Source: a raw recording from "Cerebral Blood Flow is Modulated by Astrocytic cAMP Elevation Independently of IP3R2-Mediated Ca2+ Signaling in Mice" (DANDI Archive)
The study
Astrocytes wrap the brain's blood vessels. The authors ask whether a rise in astrocyte cAMP changes vessel diameter, and whether that needs calcium release through IP3R2. Other recordings use the light-driven cAMP-making enzyme bPAC, IP3R2 knockouts or whisker stimulation; startle sessions serve as a comparison.

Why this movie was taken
It is one of several startle sessions, not chosen for what it shows. An awake male Mlc1-Pink Flamindo mouse, 17 weeks, is filmed from above with a one-photon macroscope; the view spans both hemispheres of the cortex. Pink Flamindo in astrocytes brightens as cAMP rises; vessels are dark and single cells are not resolved. Left: fluorescence at fixed contrast. Right: smoothed change from the first 16 s (mid-grey none, white +7.1%, black -7.1%). Blood volume, movement and bleaching also change brightness; bleaching is not corrected, only small sideways shifts are. The clip runs 0 to 119.2 s, 150 frames 0.8 s apart, each averaging 4 raw frames, from raw frames 601-1200 of 7440. Startle times are not stored; one probably falls near 24 s, inferred from other recordings. Scale not recorded; the picture may be rotated or mirrored.

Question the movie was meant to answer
Does brightness over the cortex change during the startle session, when and where, and could blood or movement explain it?

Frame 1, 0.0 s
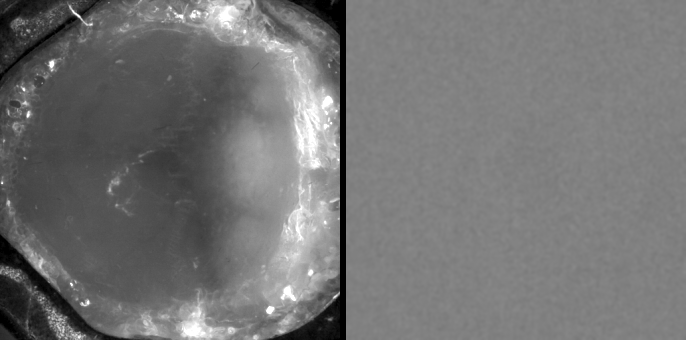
Astrocytes tile the brain beneath this window, and their endfeet sheathe its vessels, so a change in astrocyte cAMP is well placed to influence vessel tone. In other work, startle makes locus coeruleus axons release noradrenaline across the cortex. Beta-adrenergic receptors on astrocytes can then drive adenylyl cyclase through Gs and raise cAMP over tens of seconds, while alpha-1 receptors release calcium quickly; in mouse auditory cortex, startling air puffs raised astrocyte calcium but produced no detectable cAMP rise (PMC6981284). This session asks whether arousal alone, without bPAC, produces a cAMP rise that Pink Flamindo can report. Blood complicates the answer: arousal also changes vessel diameter and blood volume, and haemoglobin absorbs light, so more blood could dim the tissue and less could brighten it.

For now the brain is at its reference state, with a nearly featureless change map showing no region standing out from the first 16 s, which include this frame. Resting fluorescence is uneven. It is strongest in an area with a large middle lobe flanked by a smaller lobe on each side, possibly cerebellar vermis and hemispheres rather than cortex, and weakest near the centre of the field beside it, where blood may absorb more light. Neither level can be read as cAMP, since expression, optics and illumination also differ. The intensely bright, fibrous rim is probably tissue at the window margin, some of it autofluorescent. Large vessels are poorly defined, so their diameter cannot be judged here.

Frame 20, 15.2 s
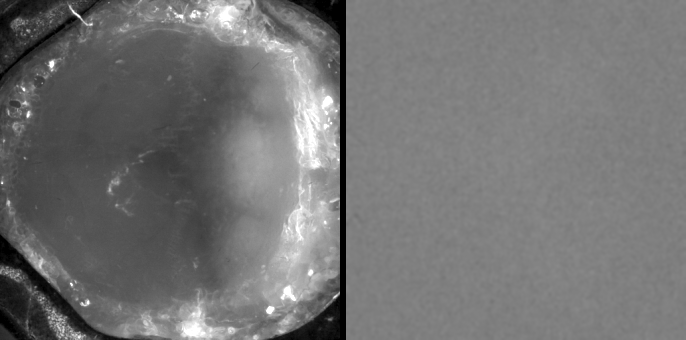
Astrocyte cAMP and cortical blood volume both appear to hold nearly steady through these 15 s, as expected for an awake mouse resting before any startle. The change map stays within about 0.2% of its reference over most of the field. The exception is near the centre, which is also the darkest part of the field at rest. It dims by 0.4% around 8 s, then brightens briefly at 10.4 s and again at 12.0 s, when a second, fainter spot toward one side brightens with it, by about 0.6% and 0.4%, for a single frame.

Such quick, shared flickers of separate sites suit small shifts of blood, perhaps in large vessels as the mouse twitches, better than cAMP, which usually builds and clears more slowly. A faint edge line at the margin at 12.0 s fits a tiny movement.

Because this whole interval lies within the reference period, the flatness is partly built in and says nothing about absolute cAMP. It does show that spontaneous fluctuations, movement and bleaching contribute well under 1% over these seconds, so a later sustained change of a few percent would stand out clearly.

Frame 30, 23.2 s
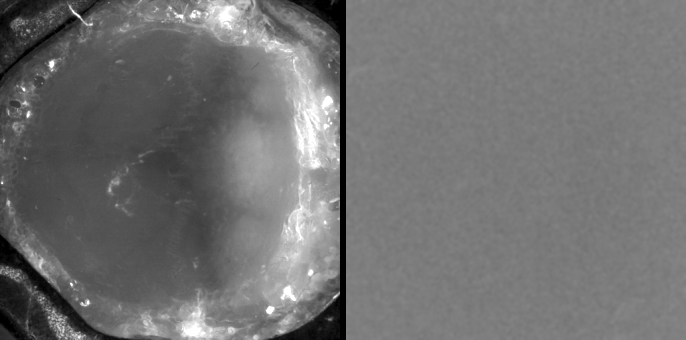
Astrocyte cAMP shows no detectable rise across the cortex up to 23.2 s. The change map stays almost uniform, and neither hemisphere nor any patch of cortex stands out. From about 17 s onward this flatness is a genuine comparison, because these frames lie outside the reference period.

The cortex does seem to dim very slightly and diffusely from about 20 s, by well under 1%, after being marginally brighter at 17-19 s. This is close to the earlier flicker, so I would not call it an event. If it is real, it runs opposite to a cAMP rise. A small, spontaneous increase in blood volume, with haemoglobin absorbing more light, or slow bleaching would explain it more simply than falling cAMP. The tissue landmarks hold their position, so there is no sign of a large movement.

If the startle does come near 24 s, this is the resting level just before it, and any response should be measured against this slight downward drift.

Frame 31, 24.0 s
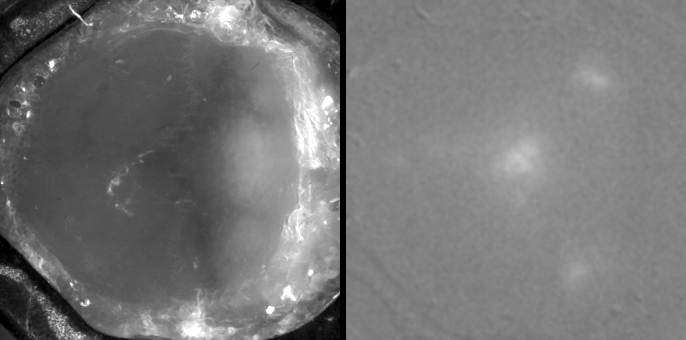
The brain surface responds abruptly, within one 0.8 s step, at about the expected startle time. A central area brightens most, by roughly 3-4% at its core, and two smaller areas brighten by 1-2%, one on either side. A faint band already runs from the centre along the presumed midline at about 1%, while the rest of the field stays near 0.5%. The central area is also the darkest place in the field at rest.

A midline band meeting two lateral sites at a dark centre resembles the sagittal sinus joining the two transverse sinuses, so the simplest reading is that large veins briefly hold less blood and absorb less light. In other mice, the large midline draining vein and meningeal veins lose haemoglobin at the onset of running, before cortical blood volume rises (PMC11931294). Astrocytes may be starting to raise cAMP too, but a receptor-driven rise usually builds over seconds, so this speed and layout call for caution.

Faint edge lines near the margin suggest a small flinch, and tissue shifting in depth could contribute, although sideways displacement is almost nil. Whether the signal keeps building or collapses will help separate these.

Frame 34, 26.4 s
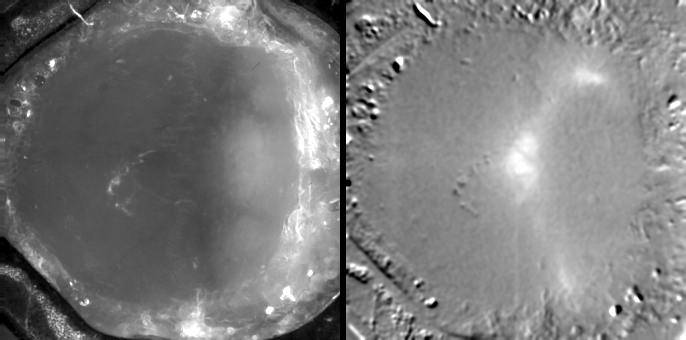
The response keeps building instead of collapsing. The central patch reaches about 5% by 24.8 s, holds level, then rises to about 6% by 26.4 s, with its core beyond the 7.1% that the map can show. The side sites strengthen unequally, to about 4-5%, and arms now join them to the centre. The band along the presumed midline is strongest at 24.8 s, near 2%, and stays at about 1.5%.

This three-armed layout resembles the confluence of the large venous sinuses, although no vessel outline can be traced here. Blood leaving or shifting within these veins as the startled mouse tenses could unmask fluorescence, which would suit the fast onset. Astrocytes along these borders may also be raising cAMP, and the persistence allows that, but the sharp start and branching pattern make blood the better explanation.

The mouse also moves: between 25.6 and 26.4 s the whole field, rim included, turns by about 0.2 degrees as one piece, leaving paired light and dark edges. The branches were already strong more than a second before this turn, so it cannot have produced them; movement of the brain in depth still could contribute.

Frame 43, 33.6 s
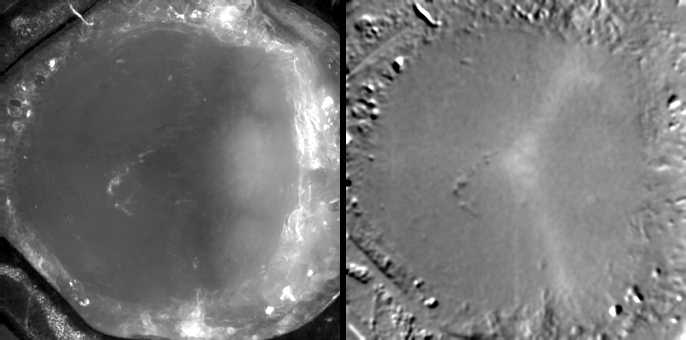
The branching response holds for about five seconds, broken once by a brief collapse, and then ends within one or two 0.8 s steps. The central patch stays near 6% until 28.8 s, falls to about 4% at 29.6 s together with both arms, and is back near 6% by 30.4 s. It then drops to about 3.3% at 32.0 s and 2.6% at 32.8 s, again with both arms. Astrocytes would need to clear cAMP through phosphodiesterases and the sensor to release it, which should give a gradual decline, and they could hardly lose and regain a third of it in about 1.5 s. Such switch-like changes fit blood returning to compressed or emptied venous sinuses as the mouse relaxes, though that is inferred. The rim does not move during either fall, so sideways displacement does not track them; depth movement still could.

The tissue between the arms behaves differently. It climbs to about 2% by 28 s, is barely touched by the 29.6 s dip, and then fades to 0.8% by 33.6 s, while the cortex beyond the arms slips from about 0.5% to slightly below reference. A fall of this kind a few seconds after arousal would fit blood entering the tissue.

If the arms are transverse sinuses, the bright tissue between them is probably cerebellum or midbrain rather than cortex.

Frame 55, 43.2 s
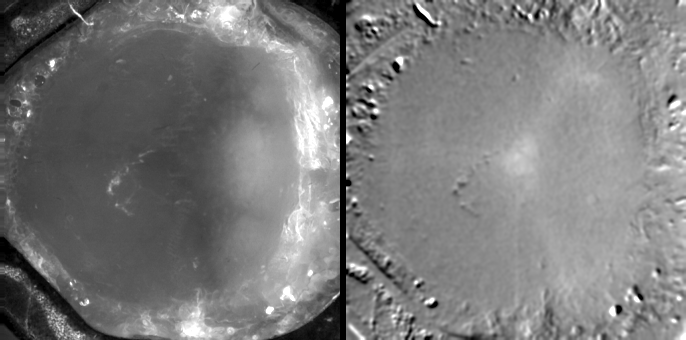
Blood probably enters the tissue first, and a slow brightening follows. The tissue between the arms falls to about 0.3% below reference by 36 s, and the cortex beyond them to about 0.6% below at 35 s. This field-wide dimming some 11 s after the probable startle suits arterioles dilating with arousal and adding haemoglobin. Everything then brightens smoothly: the tissue between the arms reaches nearly 2% by 43.2 s and the cortex about 0.4%.

Part of this rise is simply recovery from the dip, as tissue blood volume falls again. The part above reference would suit astrocyte cAMP building through adenylyl cyclase; in mouse cortex, cAMP driven by prolonged noradrenergic stimulation took about half a minute to peak (PMC6981284). A fall of blood volume below its starting level would look the same, and at this size the two cannot be told apart.

The central patch and arms also brighten, the patch from 2.7% to 3.5% at 40 s before easing to 3.3%, and the arm ends from about 1.5% to 2.5%. The branches lose contrast because the tissue between them catches up. The rim stays turned, but it does not move while the brightness changes, so the turn cannot drive the slow rise.

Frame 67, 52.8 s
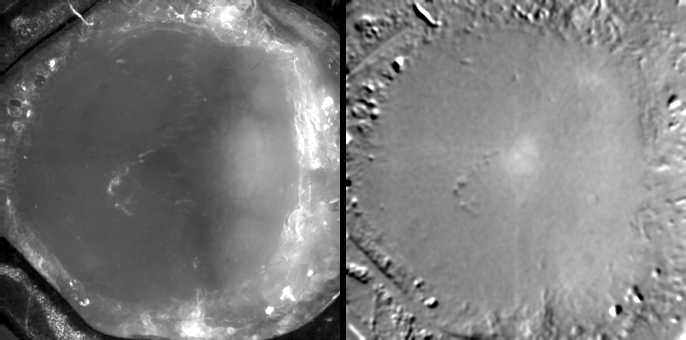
Astrocyte cAMP could be settling at a mildly raised level. The slow, diffuse brightening between the arms grows from about 1.9% at 43.2 s to 2.4% by 48 s and is then level, while the cortex beyond the arms holds at only 0.4-0.5%. It persists almost 30 s after the probable startle, which would suit cyclase activity balanced by phosphodiesterases. A lasting fall in blood volume would look the same, but bleaching would dim the tissue. The rise is strongest toward the lobed area that was brightest at rest. Probably the sensor supplies more of the light there, and background light dilutes the percentage change in dimmer cortex, so this need not mean a larger cAMP rise.

The central patch behaves differently: it declines steadily from 3.3% to 2.6% at 52.0 s, then jumps to 3.5% at 52.8 s, when both arm ends also brighten by 0.6-0.7%. This step is several times the earlier flicker. A sudden change shared by separate sites would fit blood shifting within connected veins better than cAMP. The rim's edges stay unchanged, so new sideways movement explains neither signal.

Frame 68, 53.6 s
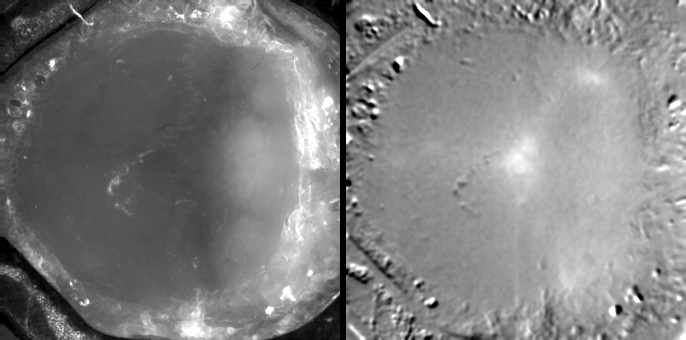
The branching pattern recruits a second time, and again almost at once. In one 0.8 s step the central patch rises from about 3.5% to more than 5%, both arm ends climb from 2.7-2.8% to about 4%, and a faint band extends from the patch along the presumed midline. This continues the step that began at 52.8 s.

The same sites respond about 30 s after the first event, so the pattern is probably fixed by anatomy. Connected venous sinuses briefly losing blood, perhaps as the mouse tenses, would explain this shared, fast onset better than astrocytes making cAMP. A second startle or a spontaneous movement could be the trigger. The rim's edges barely change, which argues against a new sideways shift but not against movement in depth.

The surrounding tissue steps up too, though less: the tissue between the arms goes from 2.7% to 3.2% and the cortex from 0.6% to 1.0%. A quick rise shared by the whole field suits a small, general fall in blood volume better than the slow component that might include cAMP.

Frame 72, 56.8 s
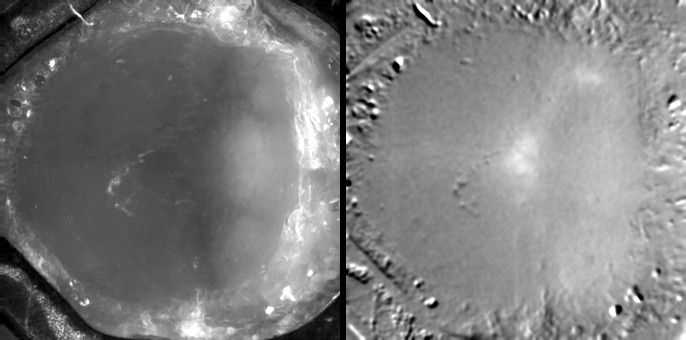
The second branching response is brief and already fading. It peaks at 54.4 s, when the central patch reaches about 6%, as strong as in the first response, both arm ends stand near 5% and the faint band along the presumed midline is clearest. The patch and arms then decline to about 5.5% and 4-5% by 55.2-56.0 s and fall again by 56.8 s, leaving the patch near 4.7%, still well above its level before this event.

Connected venous sinuses losing and regaining blood would explain why separate sites rise and fall together within a few seconds. Astrocytes would be unlikely to make and clear cAMP that fast. Brain movement in depth could also contribute, while the nearly unchanged rim edges give little support to a new sideways shift.

The tissue between the arms shares in the event, rising from 2.4% before it to about 3.6% at 54.4 s and easing to 3.3%, and the cortex rises from 0.5% to about 1.1% and eases to 0.6%. The fast change is therefore field-wide and merely strongest on the branches. The level it started from, about 2.4% between the arms, is what could still reflect sustained cAMP or lower blood volume.

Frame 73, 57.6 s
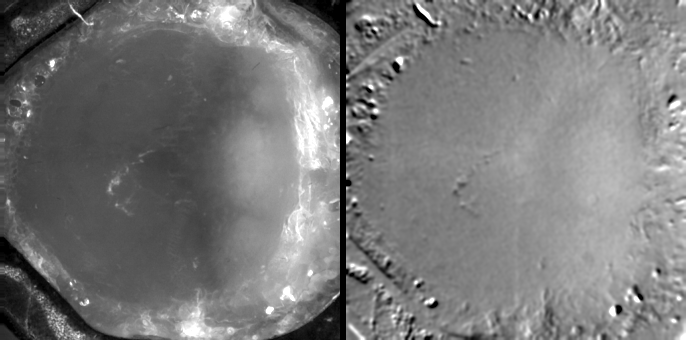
The second branching response ends as abruptly as the first. In one 0.8 s step the central patch drops from about 4.7% to 1.7%, below its immediate surroundings on the lobed side, and both arm ends fall from 3-4% to about 1.7%. The fall also cuts below the 2.6-3.5% remnant that had persisted at the centre since 32 s. Blood refilling connected venous sinuses, perhaps as the mouse relaxes, would explain this shared, switch-like loss; astrocytes clearing cAMP should dim gradually. A change in brain depth remains possible, but the rim's paired edges stay essentially unchanged.

The tissue between the former arms dims too, from 3.3% to 2.6%, and the cortex from about 0.6% to 0.1-0.2%, so the fast component is leaving the whole field. What remains between the arms is now the strongest signal left. Its survival through the collapse supports a separate, slower process, either sustained astrocyte cAMP or lower tissue blood volume, which this single signal cannot tell apart.

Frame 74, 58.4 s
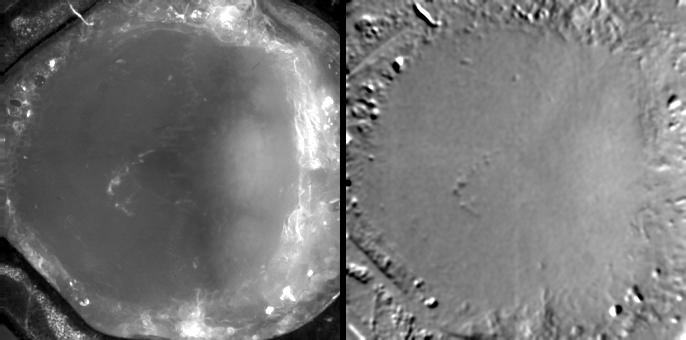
The central site completes its fall: the 1.7% remnant left at 57.6 s is down to about 0.5% by 58.4 s, and the patch and the inner part of one arm now look level with, or darker than, the tissue beside them on the lobed side. If these are venous sinuses, they have probably refilled to about their resting blood content, most of it in the previous step and the rest in this one. The difference from reference is now close to flicker, so I would not claim that they overfill.

The tissue between the former arms dims from 2.6% to about 2.1%, and the cortex slips by 0.2% to its reference level. A shared loss this small and quick would fit a slight rise in blood volume more easily than astrocytes clearing cAMP, though one step cannot establish it. The slow component has therefore outlasted both branching responses, but its origin remains unresolved. The rim's edges stay put, so new sideways movement is not responsible.

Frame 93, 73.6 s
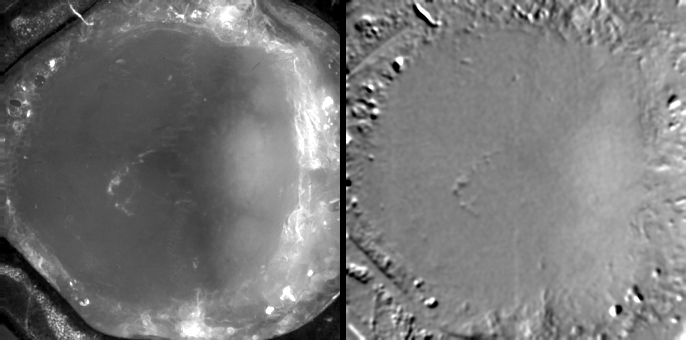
The slow component persists and is now confined to one region. The tissue between the former arms sits at 1.8-1.9% from 59 to 65 s and edges up to about 2.2% by 69-73.6 s, while cortex beyond the arms stays within about 0.2% of its reference. The former central site drifts from 0.4% to just below reference by 68 s. A faint lighter streak along one arm at 60.8 s fades over the next few seconds, and no third branching response occurs.

This steady elevation, almost 50 s after the probable startle, would suit astrocytes keeping cAMP raised, with cyclase activity offsetting phosphodiesterases. Uniform lamp drift cannot raise one region alone, and bleaching should dim the tissue; slow bleaching could, however, hide a small rise elsewhere. A lasting local fall in blood volume remains equally possible.

The raised area largely matches the lobed area brightest at rest and stops near the presumed sinuses. Sensor supply or a different brain region, perhaps cerebellum or midbrain, may therefore set its extent, so this is weak evidence for a cortex-wide cAMP rise.

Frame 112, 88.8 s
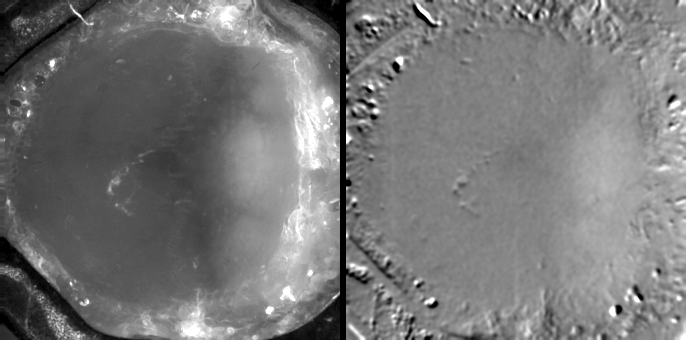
The slow component is holding: no new branching response appears, and the tissue between the former arms stays at 2.1-2.3% above reference through 88.8 s, about 65 s after the probable startle. Astrocytes would need cyclase activity to keep matching phosphodiesterases to hold cAMP raised this long. That is possible if noradrenergic tone stays high, but nothing here shows it. A persistent local fall in blood volume, or a lasting small change in brain depth or focus, would also produce such a plateau.

The border of this region becomes somewhat clearer from about 84 s, because the former central site and one arm turn slightly darker than the tissue beside them. If these are venous sinuses, they may be holding a little more blood than at the start, opposite to their state during the fast responses, but the centre is only about 0.3% below reference, no more than its resting flicker. The remaining cortex stays within about 0.2% of reference, so a cortex-wide cAMP rise still lacks support, although slow bleaching could hide a small one.

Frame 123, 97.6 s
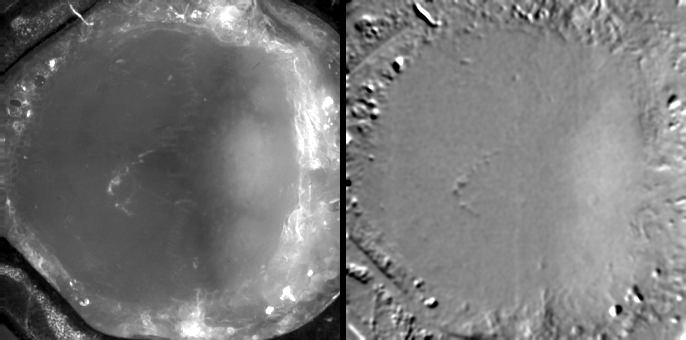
The system stays steady from 88.8 to 96.8 s and then begins to change. The tissue between the former arms keeps its brightening of about 2.2%, more than 70 s after the probable startle, with no sign of decay. If astrocyte cAMP is responsible, production must still be matching breakdown by phosphodiesterases. Such a flat plateau with no visible return would fit equally well with a lasting fall in blood volume or a small lasting change in depth or focus. The remaining cortex stays near its reference level, so a cortex-wide cAMP rise still lacks support.

At 97.6 s several sites move together in one step. The former central site, slightly dark until then, rises by about 0.8% to just above reference, one arm end rises by 0.7%, the plateau by 0.4% and the cortex by 0.2%. If the central site is a venous confluence, it has probably started to lose blood, with a weaker loss across the field. The change is under 1% and rests on one frame, but it is several times the flicker of the preceding seconds and its speed argues against cAMP.

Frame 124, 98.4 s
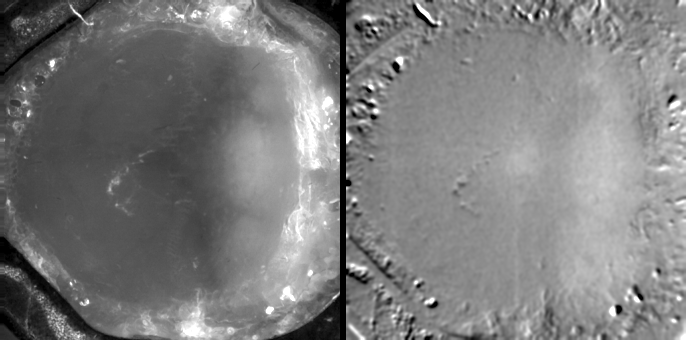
The central site brightens a third time, about 45 s after the second response began, again in an abrupt step. The patch goes from 0.6% to 2.6% above reference in 0.8 s, and the arm ends reach about 2.3% and 2.5%, so this response is so far much weaker than the first two. It continues the small shared rise at 97.6 s. If these are connected venous sinuses, they are probably losing blood again, perhaps as the mouse tenses or is startled once more. Astrocyte cAMP should build more gradually.

The plateau between the arms and the wider cortex also rise together, by about half a percent, to 3.2% and 0.7-0.8%. A shared step this quick suits a small fall in blood volume, or a slight change in depth, better than cAMP synthesis. The rim's edges barely change, so a new sideways shift is unlikely. One frame cannot show whether this response will last.

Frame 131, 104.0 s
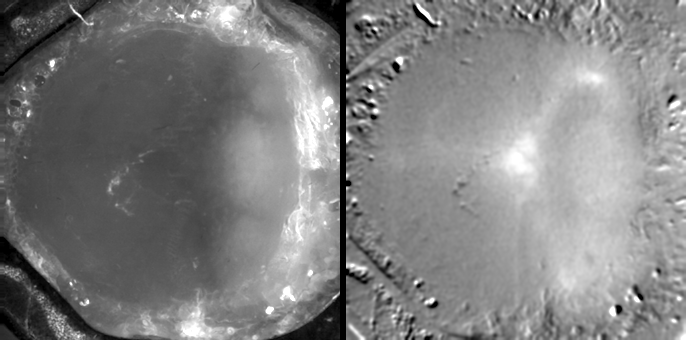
The branching pattern returns at full strength after a false start. The central patch reaches about 3.2% at 99.2 s and loses more than half of that by 100.0 s. It then climbs again, to 3.7% at 102.4 s and about 6% by 104.0 s, equal to the first two responses, with its core again beyond the map's range. One arm end is bright by 103.2 s, both reach 4.5-5% at 104.0 s, and the links to the patch fill in. So the weak response at 98.4 s was only a brief forerunner.

This rise takes about four seconds, so speed alone argues less strongly against astrocyte cAMP. Yet the quick reversal at 100.0 s and reuse of the same branches still favour connected venous sinuses losing blood, perhaps as the mouse tenses in two bouts. Depth movement remains possible, while the rim's edges barely change.

The tissue between the arms follows the same course more weakly: 3.3% at 99.2 s, 2.6% at 101 s, then 3.9% at 104.0 s, its highest so far, with the cortex reaching about 1%. The fast component is thus again field-wide, which fits blood or depth better than a local rise in cAMP.

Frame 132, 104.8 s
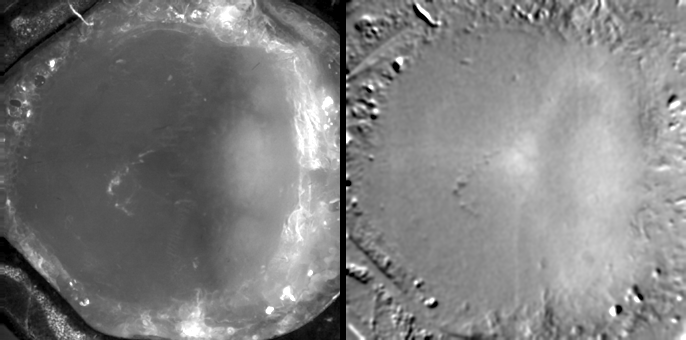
The third branching response starts to collapse within one 0.8 s step of its strongest point. The central patch falls from 6% to about 4%, and both arm ends drop from 4.5-5% to just over 3%, below the level of the tissue between them. Astrocytes could have built cAMP over the preceding few seconds, but phosphodiesterases and sensor unbinding would be unlikely to reverse a third of it this fast. The abrupt loss therefore weakens the allowance I made for cAMP from the slower rise. Connected venous sinuses refilling, perhaps as the mouse relaxes, explain the shared fall better.

The drop is incomplete, leaving a central remnant for now. The rim's edges hardly change, so sideways movement is not responsible, though depth movement could be.

The tissue between the arms does not fall with them in this step; it stays at about 3.8%, still well above the 2.2% it held before the event. Tissue blood content therefore lags the branches, or a separate process is adding to it, and this signal alone cannot show whether that is cAMP or lower blood volume.

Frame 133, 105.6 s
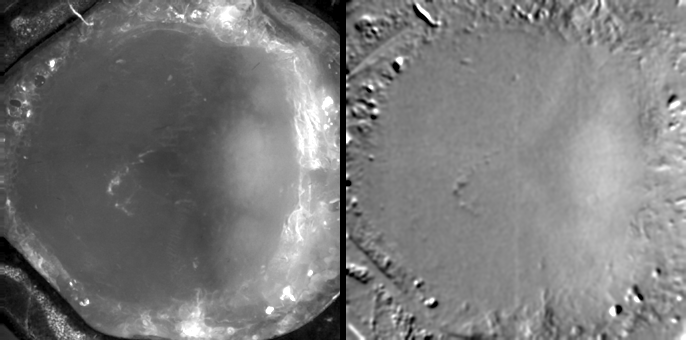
The central site finishes its fall: the 4% left at 104.8 s drops to about 0.7% one step later, and the patch and the inner part of one arm now look level with, or darker than, the tissue beside them on the lobed side. This ending repeats the two-step loss at 57.6-58.4 s, unlike the first response, which left a remnant for about 25 s. Astrocytes would have had to clear cAMP, and the sensor release it, from 6% to under 1% in about 1.6 s, which is implausible. Connected venous sinuses refilling to about their resting blood content remain the better explanation, with a return in brain depth as the alternative.

The wider cortex and the tissue between the arms dim together by 0.6-0.7%, which also suits a rise in blood volume. The plateau still stands near 3%, most clearly where resting fluorescence is brightest, above the 2.2% it held before this response. It has outlasted all three branching responses, with its origin unresolved.

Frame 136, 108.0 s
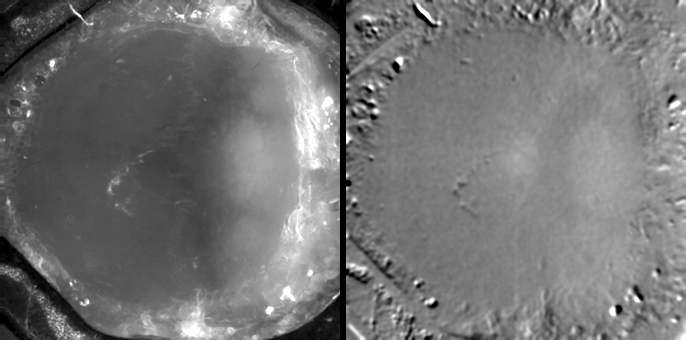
The two signals now move in opposite directions. The plateau between the former arms, already falling from its high of 3.9%, fades from 3.1% at 105.6 s to 1.8% by 107.2 s and 1.6% at 108.0 s, below the 2.2% it held before the third response. The cortex dips with it, to about 0.3% below reference. Astrocytes could be lowering cAMP, but losing this much within two seconds is fast for phosphodiesterases and sensor unbinding. More blood entering the tissue explains it better, perhaps as vessels dilate after the bout that probably drove the third response. The whole field also dipped after the first response, at 35-36 s, in keeping with this. At least part of the plateau signal therefore probably reflects blood, though a slower cAMP component could remain beneath it.

The central site meanwhile brightens again, from 0.7% at 106.4 s to 1.3% at 107.2 s and 1.6% by 108.0 s, without clear arms. If it is a venous confluence, it may be losing a little blood once more. The rim's edges barely change, so sideways movement is unlikely, but depth movement remains possible.

